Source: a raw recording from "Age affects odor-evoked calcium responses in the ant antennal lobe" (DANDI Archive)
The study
The authors use volumetric two-photon imaging of the antennal lobe in living clonal raider ants (Ooceraea biroi) to ask whether odour coding differs between nurse-like ants about two weeks old and forager-like ants about two months old. Ants received five general odorants, two alarm pheromones or paraffin oil solvent; odours were at 3% or 48%.

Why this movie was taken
It is one recording of many, not chosen for what it shows. A 15-day-old worker received 3% 4-methyl-3-heptanone (alarm pheromone), triggered from 2.4 to 7.4 s. GCaMP6s reports calcium in Orco-positive olfactory sensory axons in the glomeruli. Right lobe; up is lateral, right is anterior, though the picture may be rotated or mirrored. Top row: mean of 4 planes, 25-70 µm deep; bottom: mean of 4 planes, 85-130 µm. Left: fluorescence, with separate contrast per row. Right: dF/F against the first 3 volumes (dark grey none, brighter a rise, black a fall). 40 volumes, 1.21 s apart, 0 to 47.18 s; 0.385 µm pixels. Only 8 of 33 planes are used, so some glomeruli are missed. Planes are aligned in x and y only; depth shifts can cause flicker or mottling, and bleaching is uncorrected.

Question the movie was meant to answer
Does calcium in the imaged glomeruli change around the odour presentation, and if so where, when and in which direction?

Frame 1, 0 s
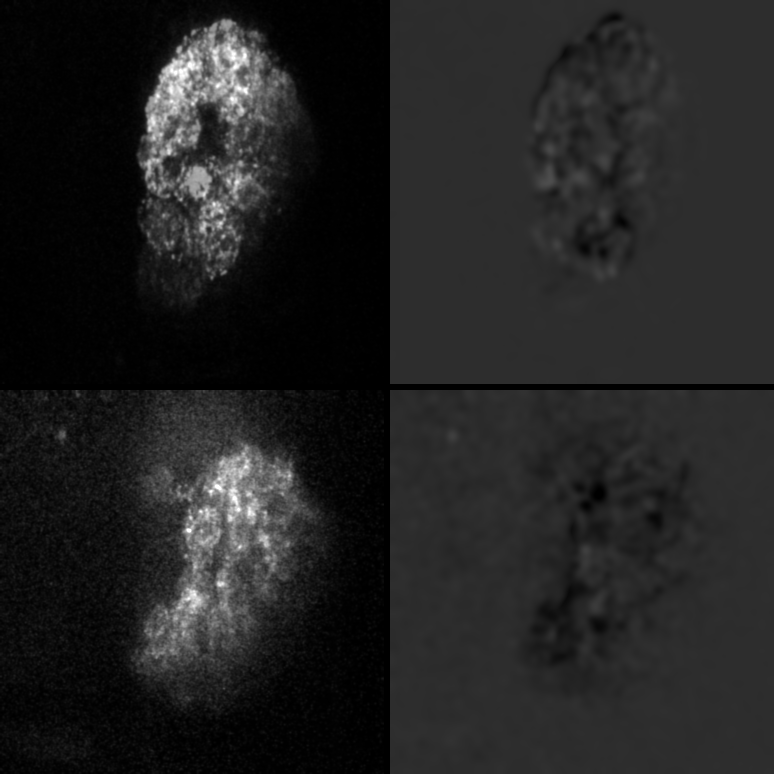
The antennal lobe is resting before the alarm pheromone arrives, its sensory axons holding only baseline calcium. Those axons come from Orco-positive olfactory neurons in the antenna. In insects generally, neurons expressing the same receptor converge on one glomerulus, where they synapse onto projection neurons and local interneurons. An odorant that opens their receptor-Orco channels makes them fire, and calcium enters their terminals and drives transmitter release. GCaMP6s reports that presynaptic calcium, so the movie reads the lobe's input, not its output. The test is which glomeruli 4-methyl-3-heptanone recruits in this young, nurse-age worker.

In the shallow planes the axon terminals pack into rounded, grainy glomeruli around an unlabelled gap, probably neuropil or tract without Orco axons. One compact glomerulus beside that gap glows evenly, which could mean dense terminals, high reporter level or high resting calcium. It is so flat for its brightness that the detector may also be clipping in one of the averaged planes, which would hide part of any rise there. Deeper, the axons look more streaky, perhaps bundles running between glomeruli.

No whole glomerulus stands out as active in dF/F. The shallow lobe's lower end shows small dark patches, while the deep axons as a whole sit about 7% below their own three-volume baseline. Both precede the odour, so they reflect spontaneous fluctuation or slight depth shifts, not odour-evoked inhibition.

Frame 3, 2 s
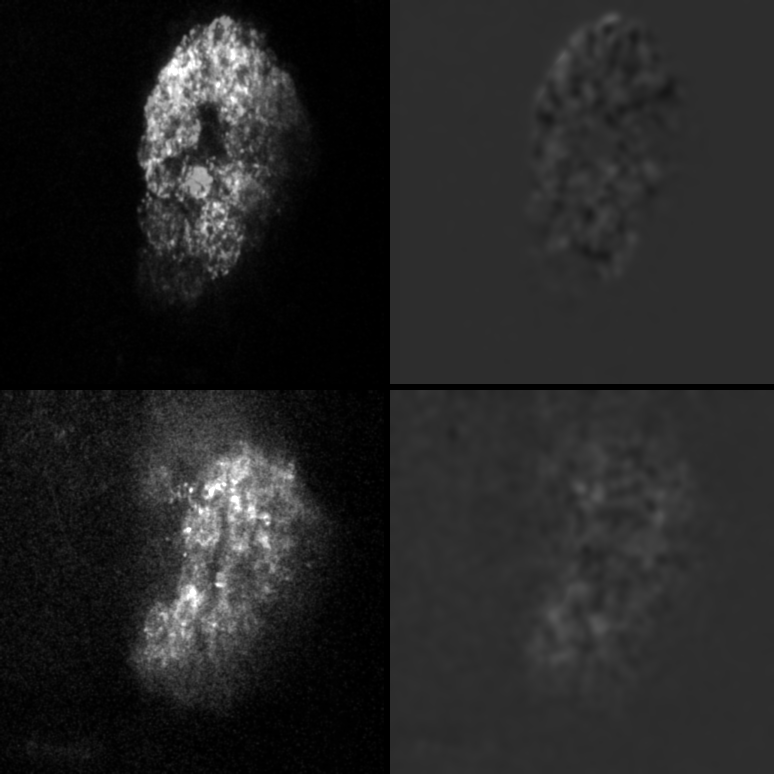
The sensory axons are still near rest: no glomerulus has raised its calcium as a unit, although this volume falls right at the 2.4 s trigger. Odour must still travel to the antenna, open receptor channels and drive spikes to the terminals, so the lack of a response here says nothing yet about tuning.

In the deep planes, the axons that were low at 0 s have climbed across the whole lobe and are now about 6% above baseline. Because all three volumes form the baseline, a low first one pushes the others above zero, and the climb began before the trigger, so this need not mean the odour excited those axons. A small depth shift or spontaneous activity would fit better. The shallow terminals show speckle that rearranges from volume to volume without following glomerular borders. Even the compact bright glomerulus dips about 7% at 1 s and is back near baseline at 2 s. That is the noise a real response must exceed. Any very early response in this volume would also be partly absorbed into the baseline.

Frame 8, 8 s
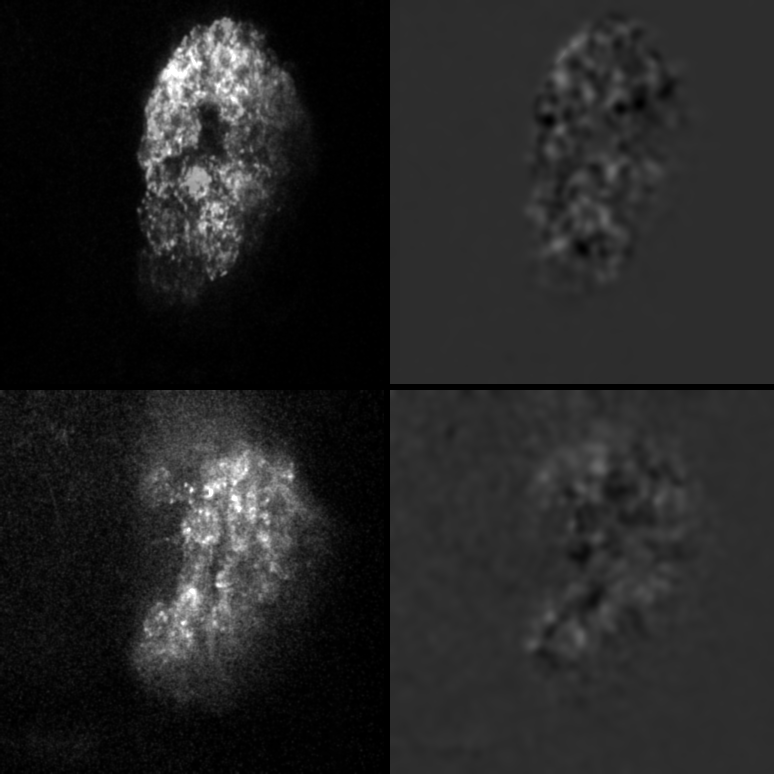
The alarm pheromone's trigger window has passed with only a weak, mixed rise in the sensory axons, and no glomerulus stands out clearly as a unit. From 4 to 8 s the deep axons stand about 3-8% above baseline, and the shallow ones rise up to 7% at 5 s and fall back. The deep rise began before odour could act, and a faint haze outside the lobe brightens as well, as it does in recordings with other odours, so most of it is probably not pheromone-specific.

The most interesting place is a ring-like glomerulus near the deep lobe's lower end, beside a grainy cluster at the edge. Its inner side reaches roughly 20% above baseline at 7-8 s, against 3-6% for the lobe. In another recording from this ant, a deep glomerulus at about the same place rose by nearly 50% after the same pheromone, so weak calcium entry here is plausible. Yet small spots at the edge cluster and near the opposite end rise as much or more, and rises and falls sit side by side in the shallow neuropil. Tissue drifting in depth would explain that better than neighbouring axons being excited and inhibited. The ant may be moving in reaction to the pheromone, but that is a guess.

The compact bright shallow glomerulus stays within about 6% of baseline, though possible detector clipping makes that weak evidence. Earlier work in this species found alarm pheromones recruit only a few glomeruli, which the sampled planes could miss.

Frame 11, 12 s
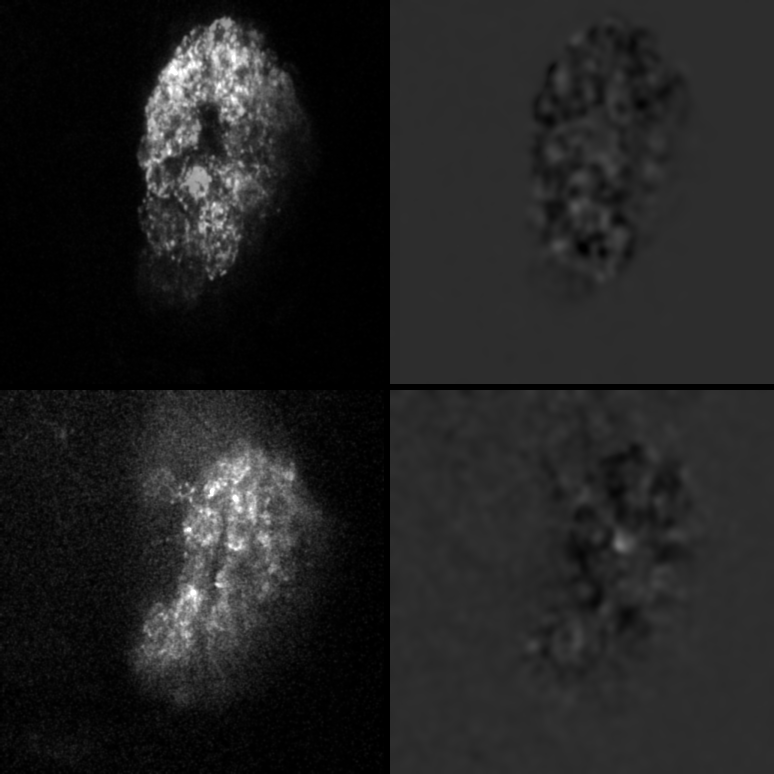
A small spot of sensory terminals in the middle of the deep lobe rises abruptly at 12 s, from about 4% to 33% above baseline, the clearest compact rise so far. It is absent at 11 s and matches a brighter patch in the fluorescence, so calcium may be entering one small glomerulus or part of one. Yet it starts almost 5 s after the trigger ended. In other recordings of this pheromone, from this ant and another, the responding glomerulus lay nearer the lobe's lower end and was already rising by 6-8 s. In this ant, terminals near the present spot answered isopropanol instead. A pheromone response is therefore unlikely, though a spontaneous burst is possible.

A depth shift is a strong rival. The deep axons as a whole drop by about 6% in one step at 10 s and stay below baseline, and the edge cluster that had brightened falls back with them, weakening the case for local input there. The ring-like glomerulus near the lower end also sinks, though it stays about 10% above the lobe's average. The mottling rearranges in both depth ranges, so the fall comes more likely from displacement or bleaching than inhibition. The compact shallow glomerulus stays near baseline. Whether the new spot persists and decays at GCaMP6s speed will help decide.

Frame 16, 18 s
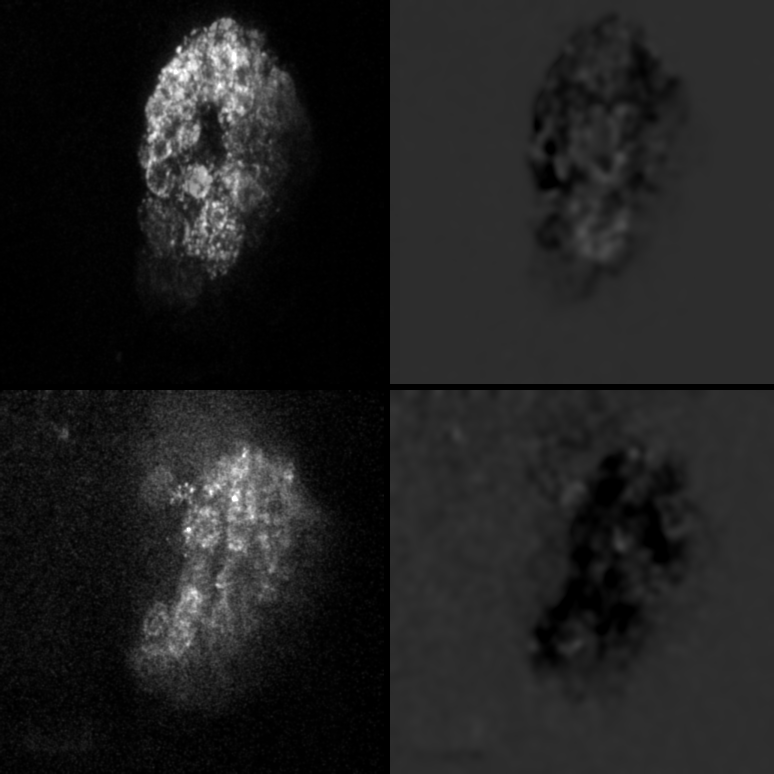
The deep sensory axons lose signal across most of the lobe, without any glomerulus switching on. They hold about 8-10% below baseline from 13 to 17 s and then step to 18% below at 18 s. Local interneurons can inhibit axon terminals in other insects, but calcium loss alone would not redraw anatomy. Here a small ring-shaped glomerulus sharpens at the deep lobe's edge, and the compact shallow glomerulus changes from an even glow to a brighter rim around a dimmer core. The tissue is therefore probably moving in depth. Bleaching may contribute, but it would not explain the sudden step or these new outlines.

Shallow terminals support this: patches at one edge go dark at 16 s, largely recover at 17 s and darken again at 18 s, while the terminals at the lower end brighten modestly in the same volumes, as a rocking lobe would produce. A faint shallow glomerulus beside that lower end drops to about 23% below baseline at 18 s as its border blurs.

The central deep spot falls from about 33% above baseline to 5% over 6 s and becomes a crescent, but its surroundings sink almost as far. That lingering contrast is not the clean decay of one brief GCaMP6s transient, so displacement now seems likelier, although sustained local firing remains possible.

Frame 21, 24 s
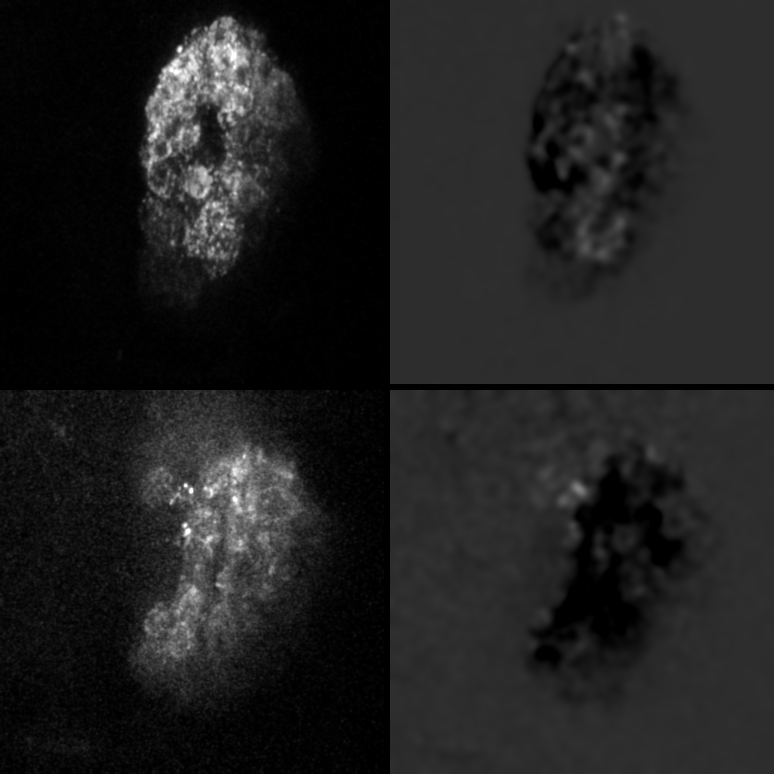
The shallow sensory axons are flipping between two states, which fits a lobe rocking in depth better than odour coding. At the lower end, terminals that were raised at 18-19 s fall below baseline at 21-22 s, then rise again at 23-24 s. Terminals along one side do the reverse, recovering and then going dark. The compact glomerulus looks more even during the 21-22 s phase and rimmed again afterwards. Calcium bound to GCaMP6s would probably not rise and clear in opposite directions so synchronously while outlines also change.

The deep axons hardly recover while the shallow ones do at 21-22 s, but they are caught in the next switch: they drop about 10 points, to 25% below baseline, at 23 s and regain about 6 at 24 s. Regaining signal so fast is not bleaching. A slower drift or some bleaching therefore probably adds to the rocking; lasting presynaptic inhibition cannot be excluded but has no glomerular pattern. Bright puncta beside a small outlying deep glomerulus strengthen, fade at 23 s and return at 24 s as its outline sharpens, so they too probably move into the plane. Still, no glomerulus shows a convincing alarm-pheromone response.

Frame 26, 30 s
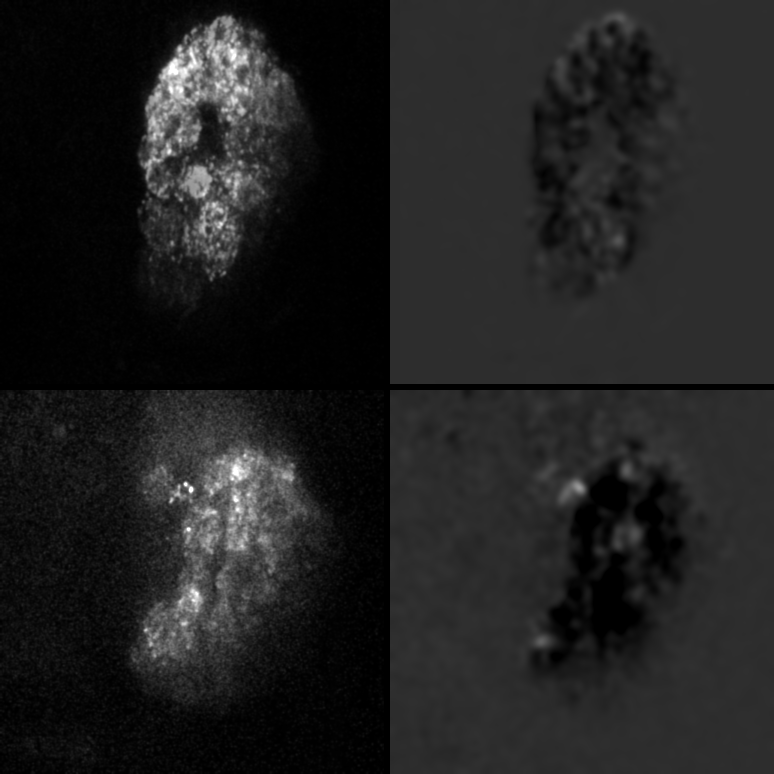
The shallow sensory axons keep switching state without settling into an odour pattern, so lobe movement still explains them best. Their side terminals, dark at 24 s, recover partly at 25-27 s, darken to about a third below baseline by 29 s and return at 30 s to roughly their 25-27 s level. Recovery within one volume argues against bleaching as the main cause of the shallow swings. The compact glomerulus becomes evenly bright again in the recovered state, as expected if the same optical section has returned.

The deep axons share this switch: they drop about 10 points at 28 s and regain nearly all of it by 30 s. The puncta beside the outlying glomerulus weaken at 28-29 s, along with the haze around them, and return at 30 s as the shallow side recovers. This coupling across depths favours movement over independent firing. Most deep axons still sit some 17% below baseline, so a lasting offset or bleaching probably remains. The small central spot dips with the lobe at 28 s and is only back at baseline by 30 s, looking bright because its surroundings are lower. A lower-edge patch is about 5% above baseline at 30 s. Local calcium is possible, but more than 20 s after the trigger neither is convincing evidence of an alarm-pheromone response.

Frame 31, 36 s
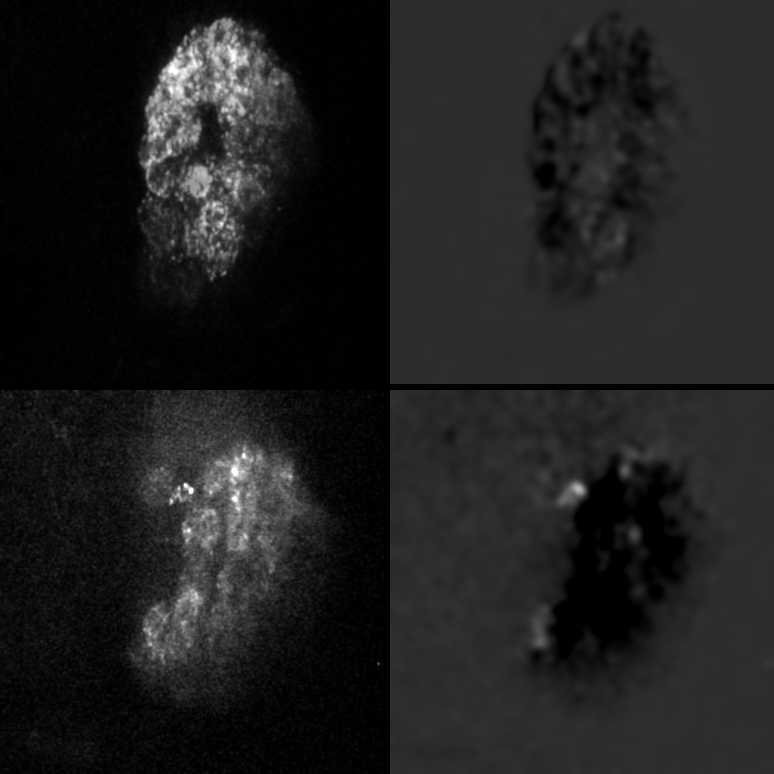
The deep sensory axons lose more signal, mostly from 34 s, while their glomeruli become easier to tell apart, so the lobe has probably shifted again in depth. By 36 s, two ring-like glomeruli replace the grainy cluster at the deep lower end, and another beside the central axons shows a clearer rim. In honeybees, sensory terminals concentrate in the glomerular cortex, so a section through a glomerulus's middle would give such rings. Bleaching or inhibition could lower the signal but would not redraw these borders.

The central spot shrinks, and the lower-edge patch lengthens along one ring's rim, again favouring displacement over whole-glomerulus calcium entry. Shallow axons stay mildly and unevenly low until 34 s; at 35-36 s one side darkens and the lower end rises slightly, resembling the earlier rocking.

The puncta beside the outlying glomerulus stay bright through that switch, so the tight coupling across depths I suggested at 30 s is weaker than it looked. Sustained local calcium there remains possible, but no glomerulus responds as a unit.

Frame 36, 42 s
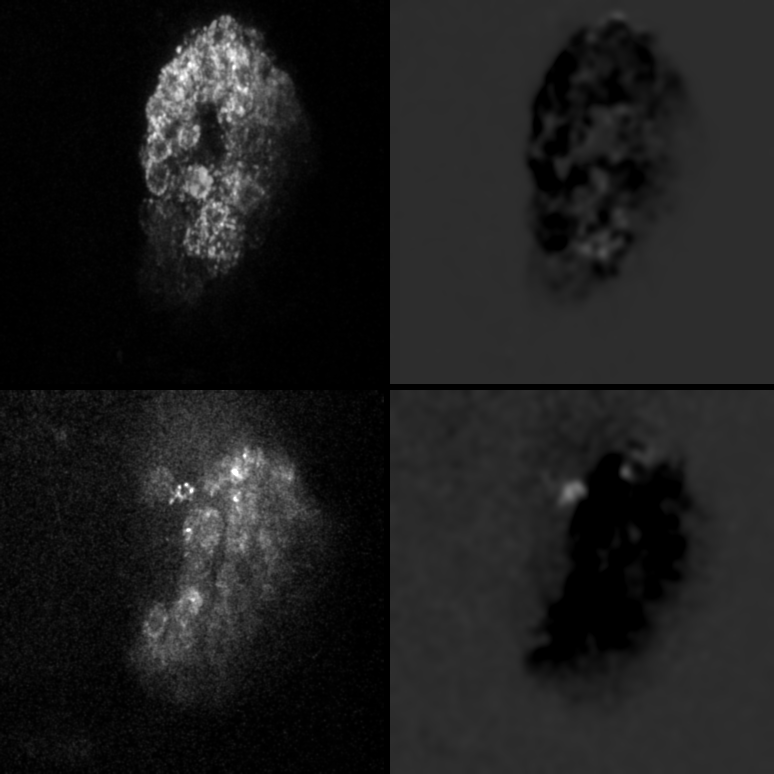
The lobe has probably rocked in depth again, bringing back glomerular outlines in the shallow axons rather than producing an alarm-pheromone response. The shallow axons dim from about 9% below baseline at 36 s to 13% at 38-39 s and 17% at 40 and 42 s, when they become strongly mottled. In that last volume, small ring-shaped glomeruli stand out along the darkened side and beside the unlabelled gap, while the lower end rises modestly. The same rings appeared in the earlier dark phases near 18, 24 and 29 s, so the lobe is returning to a position it has held before. Lasting inhibition or bleaching could dim terminals, but neither would redraw the same rims again and again.

The faint shallow glomerulus beside the lower end has now lost about half its starting signal, in steps, with its border blurred. A whole glomerulus going dark could mean inhibition, but the steps and the late timing fit its slipping out of the plane better.

The deep lower-edge patch fades and is gone by 42 s, as one of the two rings there narrows into a smaller, cleaner outline. That further weakens the case for calcium entry at the patch. The deep loss otherwise persists. The puncta beside the outlying glomerulus stay positive but dim somewhat at 41-42 s, during the shallow change; local activity there remains unresolved. About 35 s after the trigger ended, no glomerulus has clearly responded as a unit.

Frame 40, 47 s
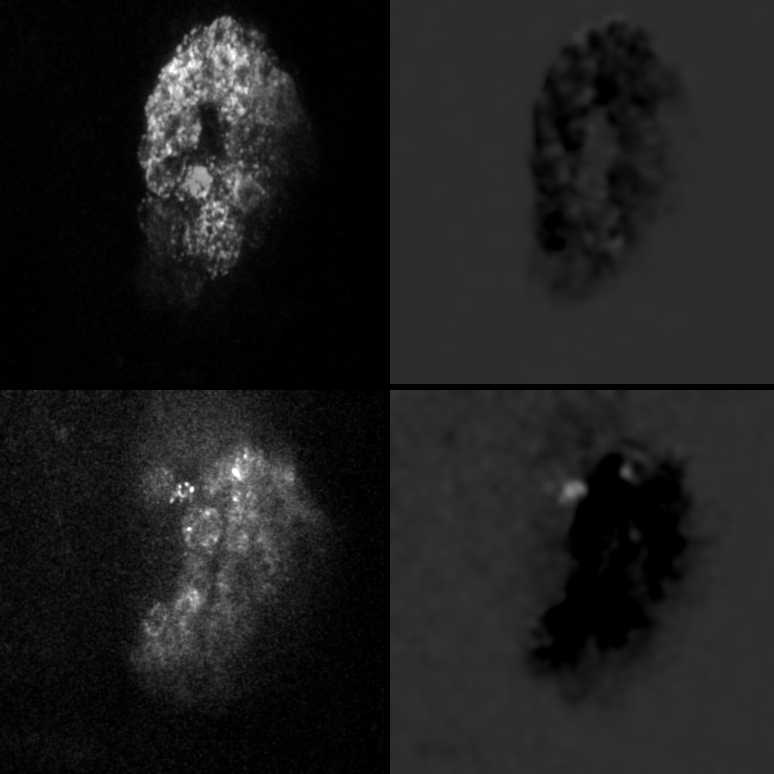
The shallow sensory axons settle into a milder pattern without a glomerular response, and the lobe is probably returning toward an earlier depth. Their strong mottling eases from 44 s, and the raised patch at the lower end shrinks. By 47 s the small rings along the side and beside the unlabelled gap have blurred back into grainy terminals. That reversal supports displacement over lasting inhibition or bleaching for the mottling, although the shallow axons as a whole regain little and remain about 14% below baseline. The faint glomerulus beside the lower end stays at about half its starting signal.

Deep axons end about 31% below baseline, with no recovery to match. In two other recordings from this ant they ended within about 8% of theirs, so bleaching alone probably explains little of this loss if the imaging was alike; a lasting depth offset fits better. The puncta beside the outlying glomerulus stay bright as the shallow picture changes; a static bright structure now in the plane or sustained local calcium would both fit.

By the end, no imaged glomerulus has shown a convincing rise or fall tied to 4-methyl-3-heptanone. The faint rise of the ring-like deep glomerulus around 7-8 s remains the best-placed candidate. Movement could hide a weak response, and responsive glomeruli may lie in the unsampled planes, so this does not show that the ant failed to detect it.

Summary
Orco-positive olfactory neurons carry odour information from the antenna to antennal-lobe glomeruli, and GCaMP6s reports calcium in their axons there, the lobe's input. At rest (0 s), the shallow terminals formed grainy glomeruli around an unlabelled gap, with one compact, evenly bright glomerulus beside it. Around the alarm pheromone trigger (2.4-7.4 s) the axons brightened broadly by up to 7-8%, with mottling; a ring-like glomerulus near the deep lower end rose by about 20% at 7-8 s, but did not stand clear of other spots. A small central deep spot rose by a third at 12 s, then faded and changed shape over about 6 s. The deep axons fell below baseline from 10 s, with sharp drops at 10, 18, 23 and 28 s; the last two partly or largely reversed, but the deep axons ended about 31% low. From 16 s the shallow terminals alternated between two states, the side dimming as the lower end brightened, while the same ring outlines appeared and blurred repeatedly. This suggests a lobe rocking in depth, with lasting displacement and perhaps some bleaching adding to the deep loss. One faint shallow glomerulus lost about half its signal in steps. Deep puncta beside an outlying glomerulus stayed bright at the end (36 and 47 s).

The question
The movie answers this only partly. No imaged glomerulus shows a convincing calcium rise or fall tied to 4-methyl-3-heptanone. The best-placed candidate is the ring-like deep glomerulus at 7-8 s: its timing fits, and a glomerulus at about the same place rose by nearly 50% after the same pheromone in another recording from this ant. Here the rise is weak, began with a lobe-wide drift and is matched by scattered spots. The 12 s central spot is sharper but late, lies elsewhere and could be displacement or spontaneous firing. The compact shallow glomerulus stays near baseline, though its signal may be clipped. The widespread deep fall (24, 36 and 47 s) comes with redrawn outlines and fast rebounds, so movement is likelier than inhibition. Bleaching alone probably explains little, since two other recordings from this ant lost far less; inhibition is not excluded. Movement could hide weak responses, and unsampled planes could hold responsive glomeruli, so failure to detect the pheromone cannot be concluded.

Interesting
1. The compact shallow glomerulus glows more evenly than its grainy neighbours (0, 8 and 47 s). Its axons may be denser, express more reporter or hold more resting calcium, or the detector may clip there. The difference is clear, its cause unknown. Imaging at lower laser power with a co-expressed calcium-insensitive label, then again after cutting the antenna, would separate these.

2. The deep puncta beside the outlying glomerulus brighten by 24 s and stay bright at 36 and 47 s while most deep axons dim. They could be sustained calcium in axon swellings or static bright structures now in the plane. I am unsure. Fast imaging of a small depth stack with a structural label, with odour, solvent and no stimulus, would test this.

3. Several deep glomeruli show bright rims and dimmer cores (36 and 47 s), so sensory terminals may concentrate at the periphery, as in honeybees. I am moderately confident, because depth changes which outlines appear. Staining axons and synapses in fixed brains would test it.

